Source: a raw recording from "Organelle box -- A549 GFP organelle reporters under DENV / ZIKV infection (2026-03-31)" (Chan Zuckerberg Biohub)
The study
Live human A549 lung adenocarcinoma cells, each well carrying one GFP-tagged organelle marker, are imaged in 3D every 6 h on a spinning-disk confocal, either uninfected or infected with Dengue or Zika virus. With this marker there are 17 uninfected fields (wells A2, B2), 9 Dengue (C2) and 9 Zika (D2).

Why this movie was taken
It is one uninfected control field, from well A2, in a collection made to compare organelles across conditions; it was not chosen for what it shows. Left: GFP-TOMM20, marking the mitochondrial outer membrane, as a maximum projection that may not span the cells' whole depth (gamma 0.7, fixed contrast; the brightest parts can saturate). Right: label-free phase of the same field, one plane. Only 4 frames, at 0, 6, 12 and 18 h after the first; cells can move, divide or detach unseen between them. 0.352 µm per pixel. No correction for bleaching, drift or focus. Virus was added only to other wells, a few hours before filming began; no channel reports infection. Fields of one well may overlap and are not independent replicates.

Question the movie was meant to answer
Without virus, what do the cells and their mitochondria look like over 18 h, and does anything change, as a baseline for the infected wells?

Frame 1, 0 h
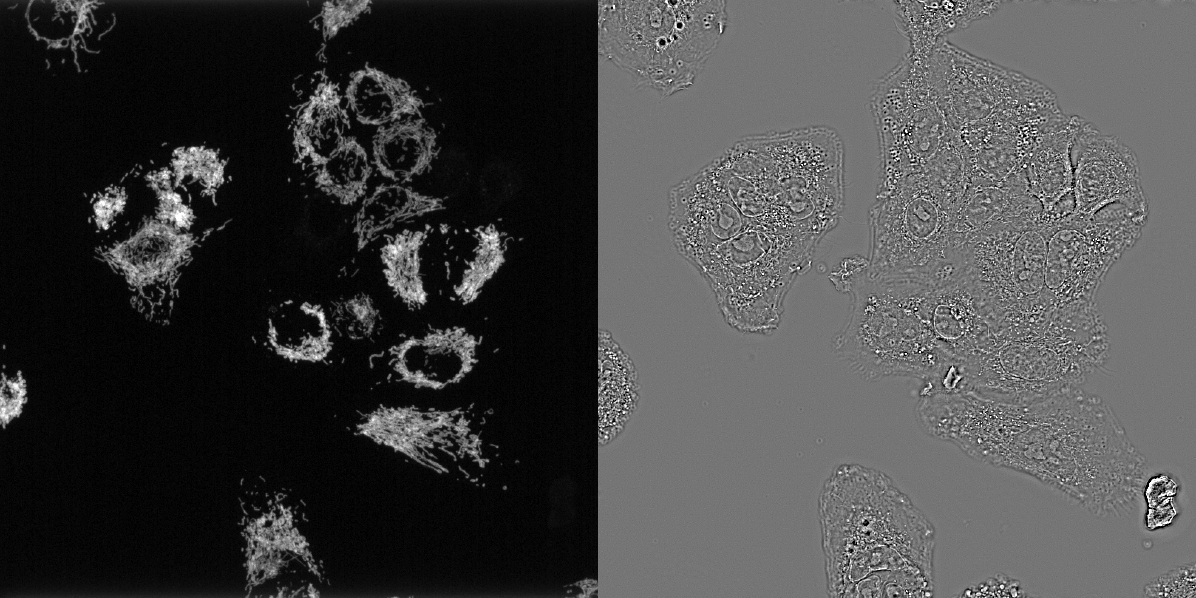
These are A549 cells, a human lung adenocarcinoma line that grows as flat epithelial islands. GFP-TOMM20 is a tagged receptor of the complex that imports nuclear-encoded proteins into mitochondria, so it outlines the outer membrane and reports mitochondrial shape and position, not respiration or membrane potential. Mitochondria normally move along microtubules and continually fuse and divide, and the balance sets whether they form long tubules or fragments. This uninfected field asks how much that arrangement varies without virus.

At the start the cells are spread and attached, in phase forming a large island, a smaller one and several cells at the field edges. Most labelled cells keep tubular mitochondria gathered around the nucleus, with short pieces scattered outward; the elongated cell below the large island has them aligned along its length. Others pack them into dense clumps, so even healthy-looking cells differ. Two facing mitochondrial arcs flank a pair of adjacent nuclei in phase, probably recently divided daughters, though a binucleate cell is possible. Several island cells show almost no GFP-TOMM20, most likely reflecting uneven expression of the tag rather than missing mitochondria. A compact, highly refractile body beside the elongated cell is probably a dying cell or its remains.

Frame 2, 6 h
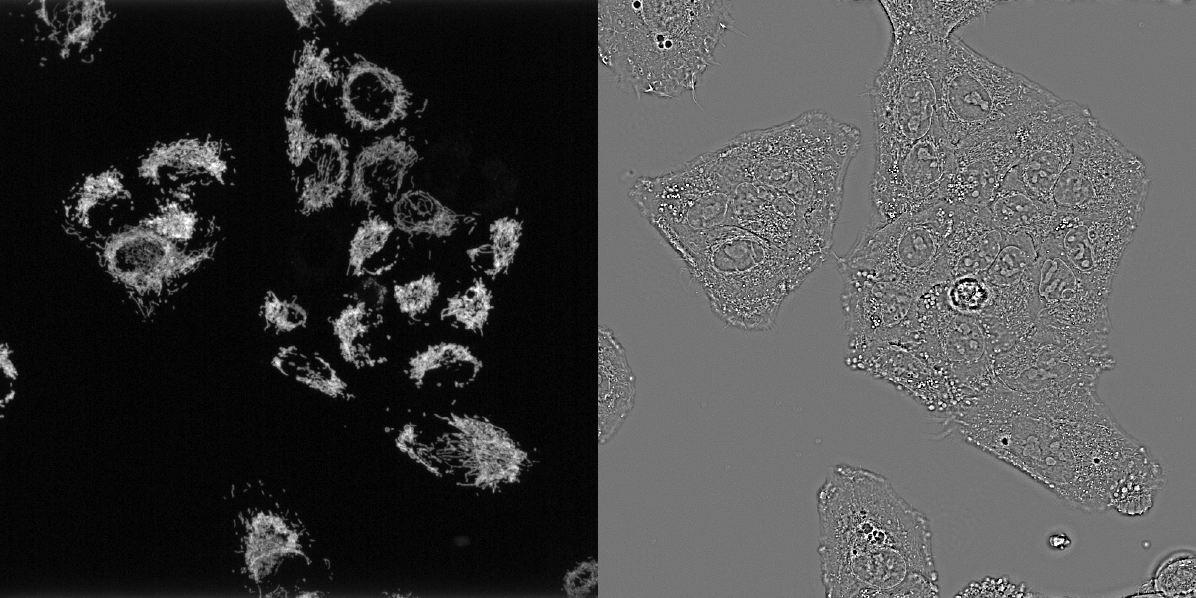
The large island has very probably gained cells by division. Its lower half held five mitochondrial masses at 0 h and now holds about eight, mostly smaller ones, while their summed GFP-TOMM20 signal rose by only about a fifth, as expected if mothers shared their mitochondria between daughters rather than new cells switching on the tag. No mitosis was caught. Four masses, each beside its own nucleus, now lie near the two former arcs, which weakens my recent-daughters reading: daughters that young would seldom divide again within 6 h, so those were more likely two cells nearing division, or a binucleate cell.

Mitochondria stay largely tubular, though many now sit to one side of the nucleus. The small island has pushed out a broad edge, and the large island's internal gaps have closed. Among its cells, the dim cell now coincides with a small, granular, refractile body with faint, broken signal, more likely dying than mitotic. At the field's corner, by contrast, a rounded cell keeps a clear tubular network, so it may be preparing to divide or detaching. The refractile body near the elongated cell has left that spot; a smaller refractile piece with similarly faint, even signal lies on bare dish about 40 µm away, probably its remnant. A vesicle-filled lump at the cell's tip carries no mitochondria and could be retracting edge or captured debris.

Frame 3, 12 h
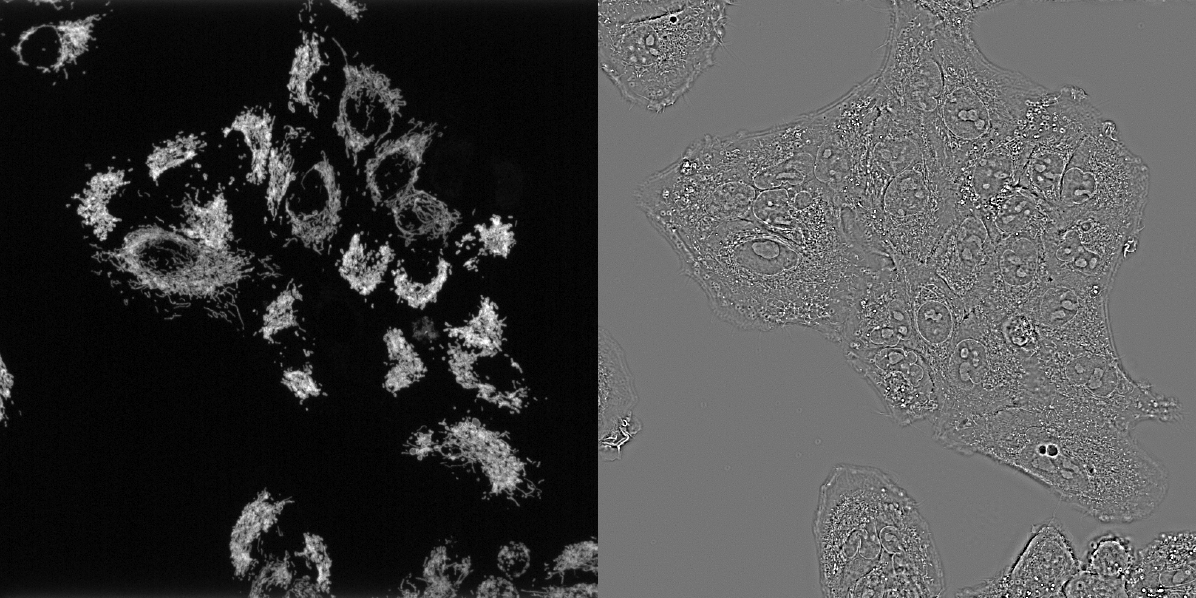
The two islands have joined into one sheet. The small island's broad edge, seen at 6 h, was probably a migrating lamella that met the neighbouring cells; A549 cells generally form adhesions on contact, though none is labelled here. The large cell of the small island now spreads its mitochondria toward the seam, with thin tubules trailing outward, probably along microtubules as its cytoplasm extended. Two elongated mitochondrial masses lie near the join. The left one has its own nucleus on the small island's side, where there are now five labelled cells instead of four, so the cell that had one wide arc at 6 h may have divided, though a rearranged neighbour remains possible. The right one probably belongs to a large-island cell pressed against the seam.

The granular, weakly labelled body persists after six hours and has moved about 23 µm in the same direction as the cell next to it, which supports death over mitosis; it is probably remains held or engulfed within the sheet. At the field's lower edge small rounded cells have appeared, one with its mitochondria broken into separate spots, so it could be dying or in mitosis. The elongated cell's tip is now smooth, so its lump was shed, absorbed or retracted.

Mitochondria remain tubular in the dimmer cells but look denser and shorter in many brighter ones. Crowding in projection, or high TOMM20 expression, could cause that without infection.

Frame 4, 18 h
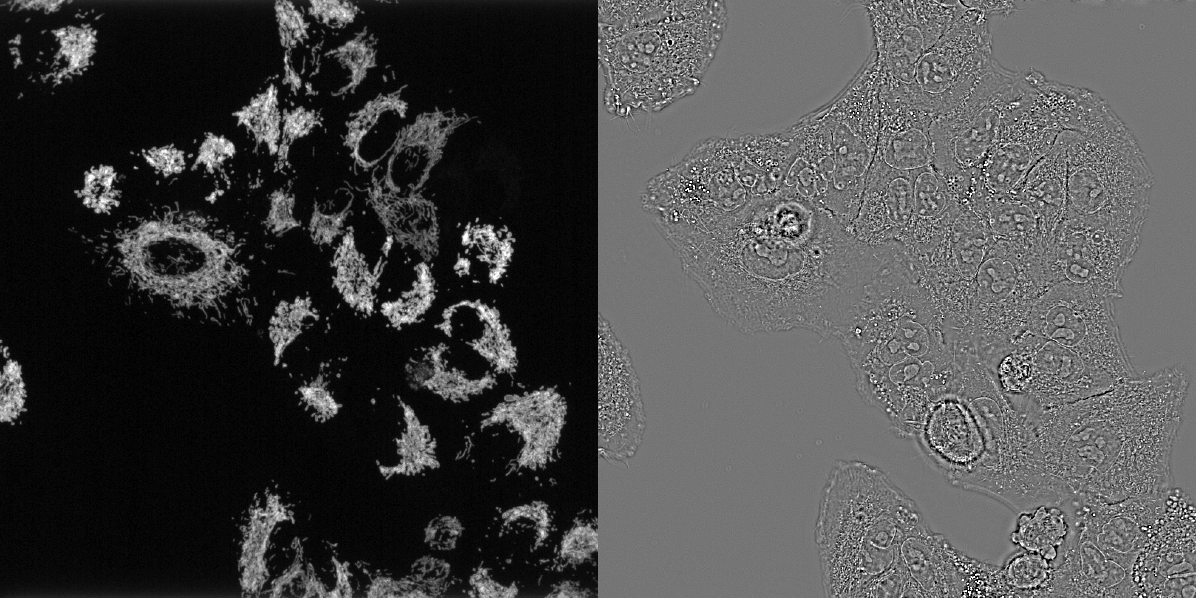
A central cell has almost certainly divided. At 12 h its dim mitochondria ringed one nucleus; now two smaller, similarly dim networks flank two adjacent nuclei, each carrying about half of the mother's GFP-TOMM20 signal, as expected when a mother shares its mitochondria. The division itself was not caught. At the sheet's lower edge a large, smooth cell has rounded up, probably for mitosis, though it could be detaching. It is as dark as the background, and an unlabelled cell that lay flat just above this place at 12 h is no longer there, so it is probably that same cell expressing little tag.

Some cells are probably dying without virus. Below the sheet, where small rounded cells already lay at 12 h, one is now covered in blebs and keeps compact GFP-TOMM20, suggesting apoptosis. A new refractile body beside the large left cell's nucleus has hardly any signal of its own and looks enclosed, perhaps engulfed debris or a dead cell on top. The older granular body persists, still weakly labelled.

The elongated cell has broadened against the sheet with its mitochondrial signal undiminished. The separate mass now beside it, with a nucleus on its left, matches a sheet cell that lay about 30 µm higher at 12 h, so a neighbour probably moved in rather than the elongated cell dividing. Mitochondria remain tubular in dim cells and dense in bright ones, with no field-wide fragmentation. The infected wells should therefore be judged against this baseline of cell-to-cell variation, rearrangement, division and occasional death.

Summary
In these A549 cells, GFP-TOMM20 outlines mitochondria, a network known to be positioned by microtubules and reshaped by fusion and division. At 0 h most labelled cells held tubular mitochondria around the nucleus, within separate epithelial islands. By 6 h the large island's lower half held about eight mitochondrial masses instead of five with only a fifth more total signal, very probably from division, and many networks sat to one side of the nucleus. By 12 h the small island had spread into its neighbour, forming one sheet. By 18 h a central cell had almost certainly divided, its two successors each holding about half its signal, and a nearly unlabelled cell had rounded up at the sheet's edge.

Cells also changed places: a neighbour probably moved about 30 µm to lie beside the elongated cell, which kept its full mitochondrial signal and so probably did not divide. Dying cells or remains appeared throughout, including one body that persisted from 6 to 18 h and a blebbing cell at 18 h. Over 18 h the area covered by cells grew from roughly 45 to 61% of the field and labelled mitochondrial area by about half, while brightness within labelled areas rose only about 6%. Each network kept changing shape and place, without field-wide fragmentation.

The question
Partly. Without virus, these cells spread, merge into a sheet and divide, and a few probably die. Mitochondria remain tubular where individual tubules can be resolved, but vary from open rings to compact crescents and dense clumps. All four frames show this variation; 0 and 6 h show the probable gain in cells, 6 and 12 h the merging, 12 and 18 h the clearest division, and 6 to 18 h the persistent remains. Two other control fields, one from this well and one from B2, also gained about half in labelled area with nearly steady brightness, and held the same mix of rings, crescents and clumps. So growing signal, crowding, clumping or a dying cell alone need not indicate infection. The field cannot give division or death rates, mitochondrial dynamics or function, and a few fields cannot represent all 17 controls. Infected wells need comparison at matched times, cell density and expression.

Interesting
1. At 12 h a bright mass lay beside the large left cell; at 18 h a refractile body lies there instead. The neighbour probably did not die: as many labelled cells remain on this side of the seam, and a lobed nucleus like its own now sits with a bright mass about 25 µm higher. The body would then come from elsewhere, perhaps a dead cell landing on or being engulfed by the large cell; airway epithelial cells can ingest apoptotic cells [PMC7448217]. Moderate confidence that the neighbour moved, low for engulfment. Imaging every 10 minutes with a membrane dye and a lysosomal marker would test this.

2. Dim cells show distinct tubules, whereas many bright cells look clumped. High TOMM20 expression might promote clustering, or the reverse: packing the same mitochondria into a smaller, thicker footprint makes a projection brighter and hides tubules. The association is moderately clear but not universal, since the bright elongated cell had parallel tubules at 0 h. Sorting cells by expression and comparing them with untagged cells stained for another mitochondrial protein would test it.

3. Many mitochondria sit in one-sided crescents, more of them after 0 h. Division may explain part of this: the left ring of the large island at 0 h was probably replaced by smaller daughter masses. Crowding alone is a poor explanation, because crescents already existed at 0 h, and rings reappear in the crowded sheet at 18 h. Microtubules probably set the position, as in Vero cells, where depolymerizing them spreads mitochondria evenly [PMC8301041]. Moderately confident in the pattern, less in its cause; label centrosomes and microtubules and follow cells through division.

